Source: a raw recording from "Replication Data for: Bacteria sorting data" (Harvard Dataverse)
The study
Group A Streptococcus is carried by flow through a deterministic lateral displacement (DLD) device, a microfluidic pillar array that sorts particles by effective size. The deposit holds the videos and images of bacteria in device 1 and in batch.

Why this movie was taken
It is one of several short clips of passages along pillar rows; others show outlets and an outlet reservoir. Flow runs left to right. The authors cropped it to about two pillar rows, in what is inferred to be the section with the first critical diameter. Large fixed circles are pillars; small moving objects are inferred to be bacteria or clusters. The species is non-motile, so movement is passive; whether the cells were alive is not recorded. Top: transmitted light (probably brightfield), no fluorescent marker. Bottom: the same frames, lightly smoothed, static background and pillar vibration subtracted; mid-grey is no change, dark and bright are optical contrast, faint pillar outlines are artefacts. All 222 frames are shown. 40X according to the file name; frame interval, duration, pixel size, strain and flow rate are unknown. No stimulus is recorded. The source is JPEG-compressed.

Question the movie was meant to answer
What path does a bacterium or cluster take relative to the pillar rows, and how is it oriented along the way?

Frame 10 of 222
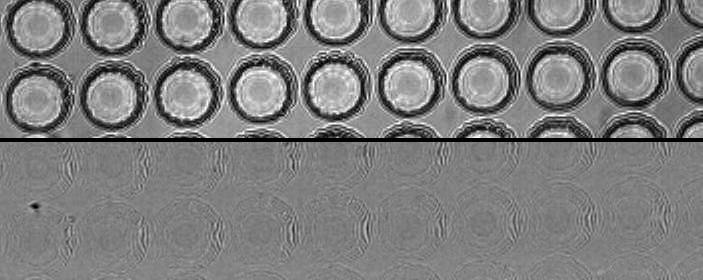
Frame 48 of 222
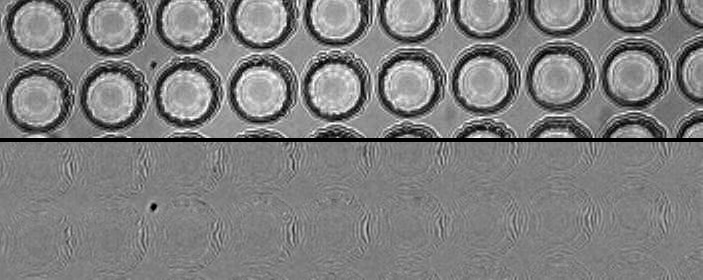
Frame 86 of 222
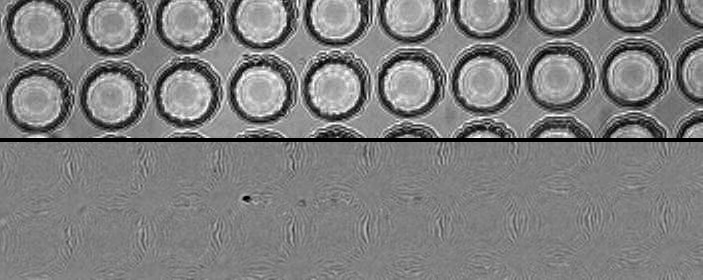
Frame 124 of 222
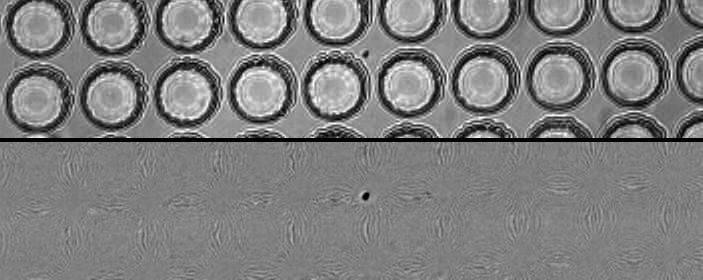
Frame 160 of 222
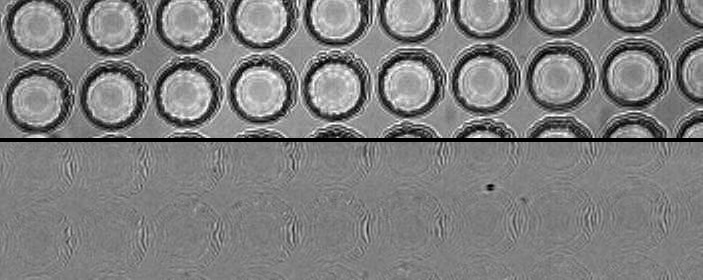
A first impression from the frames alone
Body keeps to mid-gap for nine pillars without the drift that should come before a bump. Seen: at each crown the body passes about half a spacing above the pillar centre, near mid-gap, with no trend toward the row. Known: classical DLD bumping needs a particle close enough to the pillar for its size to push it off the first stream. A body in mid-gap should first sink, pillar by pillar, until it reaches that zone. Inference: the body appears to have fluid on both sides, so simple bumping does not explain the missing drift. This weakens the notes' reading of 'bumped'. Alternatives are that the true row tilt to the flow is smaller than the apparent 1 in 24 (camera rotation or skewed flow), that the optical pillar edge is not the real wall, that the body steps sideways during its tumbles, or that the expected drop of a few pixels is hidden by measurement error.

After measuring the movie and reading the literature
Displaced bacterium holds its lane: ordinary bumping
A bacterium or small cluster drifting through a pillar sorter keeps the same height above nine pillars in a row, as expected if the pillars steer it, and the wavy shape of its path suggests that it runs below the true middle of the gap, although it looks centred in the image.

What is missing comes first: there are no tracer beads, focus stacks or device dimensions, so the real pillar wall at the body's depth was not measured.

The sorter works because each pillar diverts a thin stream across its row. A small particle in that stream crosses; one too wide for it is pushed back and follows the row. The first reader saw a dark body, probably a group A streptococcus or small cluster, pass every pillar at half the spacing without sinking, and doubted that bumping explains it.

The measurement stands. At 9 of 9 crowns the body lies near 37.8 +/- 1.0 px above the row line, 0.509 of the pitch, with a trend of +0.21 +/- 0.13 px per pillar. A passive mid-gap tracer should sink by 0.23-0.50 px per pillar. The main bodies in 3 of 3 other movies behave alike. All four clips were chosen as 'displaced', so this says nothing about how common it is.

The inference fails on two tests. First, if flow simply ran along the rows nothing would sink, but 2 faint specks, in 2 of 4 movies, cross a row downward; searches for upward paths in those movies score less than half as high. A third movie is ambiguous and the fourth shows none.

Second, a body truly at mid-gap should run almost straight along the row, by symmetry. A 2D Stokes model gives dips below 1 px between pillars at 37 px. The observed dips are 5.7, 6.2, 9.4 and 9.0 px in 4 of 4 movies. For a wall at the dark ring, such paths belong about 34 px from the pillar centre here and 32-34 px elsewhere, on the pillar side of mid-gap. I infer that the image displaces the pillar outline by 3-4 px relative to the body's plane. The lopsided dark edges and a speed peak 2.9-4.1 px to the right of the drawn centres in 4 of 4 agree.

Some results go against this. The path crest is shifted only 0.6-1.8 px, the edge is nearly symmetric by one threshold in one movie, and the speed contrast is lower than modelled. In this movie about 2 px of clearance beyond the visible radius remains. A stand-off due to tumbling could fill it, but the link between crown height and orientation (r = -0.79, n = 9) does not repeat consistently.

Locking at a constant offset is known from post arrays (PMC4985627). The source paper was not found. What is seen is row-locking; the push that causes it is inferred.

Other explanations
(a) Flow nearly parallel to the rows: about 5%. For: nearly all objects trackable over several pillars follow the row. Against: 2 specks in 2 of 4 movies cross rows downward. Crossing rate not calibrated, so a tilt smaller than 1/24 is not excluded. (b) Genuine stand-off of a tumbling non-spherical body beyond its visible radius: about 12%. For: about 2 px unexplained clearance even after the path-shape correction; crown height follows orientation here, r = -0.79, n = 9. Against: r = -0.59, -0.34, -0.01 in the other three; blurred size and 2D model are uncertain by a similar amount. A true mid-gap stand-off is contradicted by the dips in 4 of 4. (c) Gap so narrow that contact and mid-gap coincide: weak; narrow-gap models give speed ratios above 4 against 2.1-2.5 observed. (d) Sinking hidden by error: under 3%; 4 of 4 trends are non-negative.

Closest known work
Nearest opened: PMC4985627 (passages). Same: particles leave each irreversible collision with a post at the same offset and lock to a column. Differs: gravity-driven, millimetre-scale particles. PMC7770818 (review, passages): bump and zigzag modes, lane-width rule, orientation dependence for bacteria; no gap-position tracks. PMC13118485 (passages): microsphere clusters in an N=60 device, cites bacterial-cluster sorting; outlet statistics only. PMC8951003 (abstract only): rod-shaped bacteria, outlet separation. Left as new: only the particular tracks of four streptococcal bodies, no new principle.

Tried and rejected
Row tilt (3 px per pillar) as expected sink: too large. Bright tracks as tracers: mostly halo of the main body. Crossings in 193501: scores 3.2 but an upward control of 2.7, not counted; no clear crossing in 195025. Outer edge by fixed threshold: picks up neighbouring pillars at 180 and 270 degrees in two movies. Orientation control of crown height: does not repeat. First tracking run failed in the second movie, replaced in a check. Model streamlines within 1-2 px of the wall are numerically unreliable or cross the row and were not used for dips. Could processing have made it? The offset is measured frame by frame, not from a projection, and is similar before vibration removal. Background and PCA subtraction could shift a centroid slightly near pillar edges, but not by the 5-9 px dips. The authors' cropping to displaced bodies does select for row-following, so frequency cannot be inferred.

